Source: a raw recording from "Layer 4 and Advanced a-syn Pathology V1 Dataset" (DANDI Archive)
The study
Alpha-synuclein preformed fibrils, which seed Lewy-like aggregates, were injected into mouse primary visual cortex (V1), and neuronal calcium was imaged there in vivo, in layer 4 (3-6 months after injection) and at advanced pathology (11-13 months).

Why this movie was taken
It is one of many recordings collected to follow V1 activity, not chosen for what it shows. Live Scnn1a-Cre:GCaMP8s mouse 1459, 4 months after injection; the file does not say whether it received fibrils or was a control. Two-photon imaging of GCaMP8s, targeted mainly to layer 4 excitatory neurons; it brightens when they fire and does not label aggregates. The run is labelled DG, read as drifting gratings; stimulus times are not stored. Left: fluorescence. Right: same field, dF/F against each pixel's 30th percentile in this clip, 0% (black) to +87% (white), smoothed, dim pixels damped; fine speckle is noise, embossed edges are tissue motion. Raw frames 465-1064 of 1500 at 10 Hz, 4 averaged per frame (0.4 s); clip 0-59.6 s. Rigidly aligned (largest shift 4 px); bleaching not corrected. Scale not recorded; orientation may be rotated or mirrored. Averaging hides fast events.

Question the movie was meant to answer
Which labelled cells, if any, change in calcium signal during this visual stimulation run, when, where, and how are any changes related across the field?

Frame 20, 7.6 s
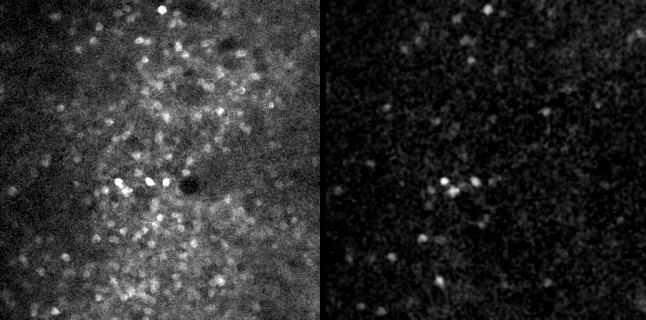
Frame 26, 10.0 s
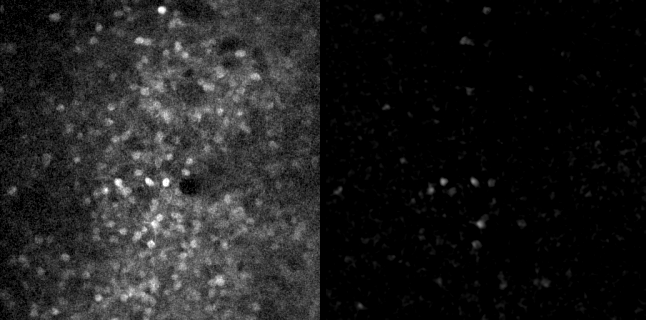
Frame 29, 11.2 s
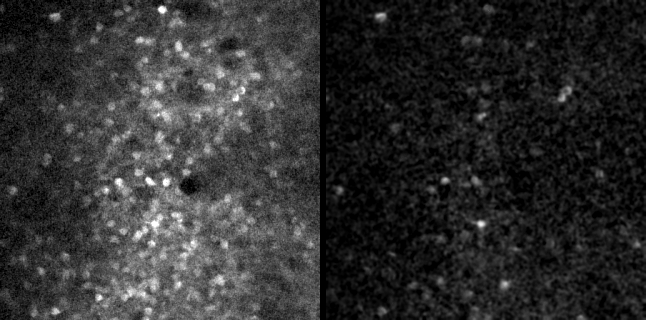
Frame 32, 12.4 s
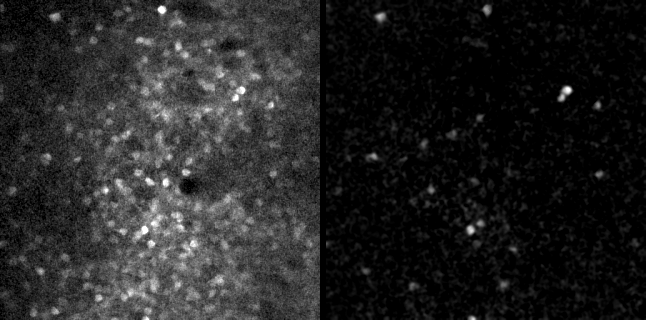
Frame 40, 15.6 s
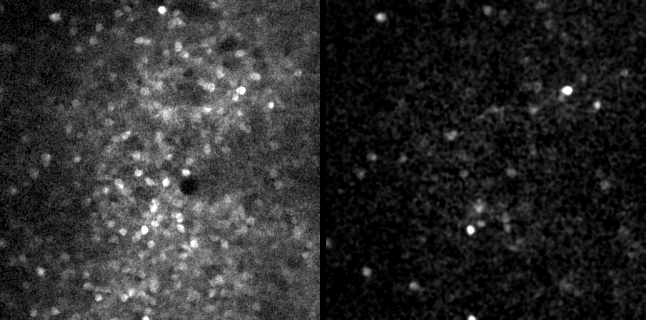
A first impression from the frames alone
The neurons active in the first 8 s appear to return as a set at about 34-41 s. Seen by matching positions across the sheets: many somata raised at 1.6-8.4 s are raised again at 34-41 s. These include the row's outermost cell and its lower neighbour, the vessel-nearest cell (about 5 s, weakly near 37-41 s), the upper-edge cell, the flank couplet (1.6 and 39.6-40.4 s), upper cells (1.6-6.8 and 38.8-40.8 s), the cell between upper group and vessel (faint at 3.2 s, strong at 39.6-40.8 s), a cell below the row and an across-vessel cell. The row's middle neuron is a clear exception: strong early, not comparably active later. Many of these cells are weak or quiet at 12-30 s. The notes stress brief handovers; this suggests a distributed ensemble with partial membership change. Inference: a repeated or similar grating, or spontaneous ensemble reactivation. Slow return of the focal plane to an earlier depth is the main rival.

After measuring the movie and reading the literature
Some early-active neurons brighten again 36 seconds later
In this one movie, 11 of 25 visual-cortex neurons that were active in the first five seconds brightened again together about 36 seconds later, possibly because similar moving stripes came round again, although the stimulus times were not stored and chance or a small focus change is not fully excluded.

The tests that would settle the cause cannot be run: grating times and directions, behaviour and z position are not stored. Also, the return is not significant once the choice of windows is corrected for (p=0.08-0.31).

What is seen is narrower than the reader's title. Activity in this layer 4 field passes between neurons in slow blocks. Of 25 neurons active at 1.2-5.2 s, 11 are active again at 38-42 s, against 6.1 expected. The early population pattern reappears at 40.4 s (r=0.38) with nothing above -0.03 at other late times, and still does without its ten strongest cells. The dF/F panel agrees. The reader's named cells check out, including the mid-row exception (86% early, 17% later), although one upper cell is also active in between. The neurons do not repeat their order, so this is a partial return of membership, not a replayed sequence.

A separate result is firmer. In 4 of 4 DG movies population rises carry a 4.0-s beat; in 0 of 2 spontaneous movies do they. In the DG movies 82 of 133, 128 of 156, 70 of 110 and 28 of 57 cells lock to it. I infer, without a log, that it is the grating cycle. The return lag, 35.6-36.8 s, is compatible with nine cycles. Neurons sharing a tuning preference being driven twice by similar gratings is therefore my leading reading, at about 50%. Against it, matched 4-s bins fail, only 5 of 11 core neurons lock to the beat, no more than the rest, the middle of the clip does not recur, and 0 of 3 other DG movies show such a return.

Internal state (20%), chance (15%) and small focus or motion changes (15%) remain. Focus-insensitive cells retain the return (0.43), but background structure covaries with population similarity (0.70), and removing that fit lowers the match from 0.30 to 0.19. The one spontaneous movie with a similar return is more suspect still (0.90).

Processing: four-frame averaging blurs onsets, which limits the order test. The 4-s beat equals ten output frames, but the spontaneous movies had identical processing and lack it. The 30th-percentile baseline and rigid alignment cannot by themselves select the same somata twice, though alignment cannot correct z. The 60-s excerpt of a 150-s run hides whether the set returned again; showing one return makes coincidence harder to judge.

Nearest opened work is PMC8397766: V1 grating responses are stable across repeats and sessions. What remains is one unlogged instance in one field. Injection status is unknown, so nothing bears on synuclein.

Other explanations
1. Spontaneous or state-linked ensemble reactivation, about 20%. For: outlasts a 4-s cycle, weak bin matching, core no more 4-s-locked than other cells, and a global brightness peak at 39.6 s. Against: larger global peaks at 52.0 and 54.4 s have template r=-0.31 and -0.40; correlation of template match with global signal after 16 s is only 0.15; removing the global signal leaves 0.39. Needed test (running, pupil) cannot be run.
2. Chance overlap of slowly varying cells, about 15%. For: selection-corrected p 0.08-0.31. Against: overlap 14 of 33 and removal of 10 cells.
3. Small focus or lateral shift returning, the reader's rival, about 15%. For: structure and population similarity covary (0.70), the tight E1-E2 inactive-structure similarity is 0.131 and the broad one is at the 93rd percentile, inactive ROIs give 0.16, and with dx/dy regressors a false peak of 0.48 after 43 s equals the true one at 0.44. Dim or subthreshold cells and a shared dependence on lag could produce the same covariation. Against: overall structure is stable until about 55 s; focus regression leaves 0.42 and 57 focus/motion-insensitive cells give 0.43, against 0.25 elsewhere; whole round somata brighten. No z record exists.

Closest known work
Nearest: PMC8397766 (opened, passages), mouse V1 two-photon, 12 grating directions in order, 8 repeats; grating responses stable across sessions. Same: grating-driven activity returns with the stimulus. Differs: stimulus times known, weeks-long, no synuclein. What is left as new is only one unlogged within-minute instance in one field.
PMC7092962 (opened, passages): around 90% of mouse V1 layer 4 cells respond to gratings; no unlogged ensemble return.
PMC8376248 (opened, passages): layer 2/3 V1 ensembles, spontaneous and evoked, recur with partial membership over days; differs in layer and time scale.
PMC8643497 (opened, passages): striatal fibrils raise S1 activity and whisking-associated correlation; no ensemble recurrence; this mouse's treatment is unknown.
PMC4338011 (abstract only): V1 ensemble patterns under anaesthesia.

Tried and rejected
Same ensemble in the other same-mouse DG run: impossible, fields do not register. Fixed 32-36 s sequence: not supported. Onset-bin matching: no match in the epochs. Repeated firing order in 11 core cells: absent. Core cells preferentially 4-s-locked: no, 5 of 11. Common run-time phase of the beat across DG movies: not found (0.41, 0.83, 0.84, 0.37 cycles). Trend and global+motion+focus regressors gave spurious late peaks (0.41-0.56) and are not relied on. Focus as sole cause: weakened but not excluded (21 against 35). Left-panel trace of the near-vessel cell is flat and partly clipped, so the right panel was used. One script failed, rerun.

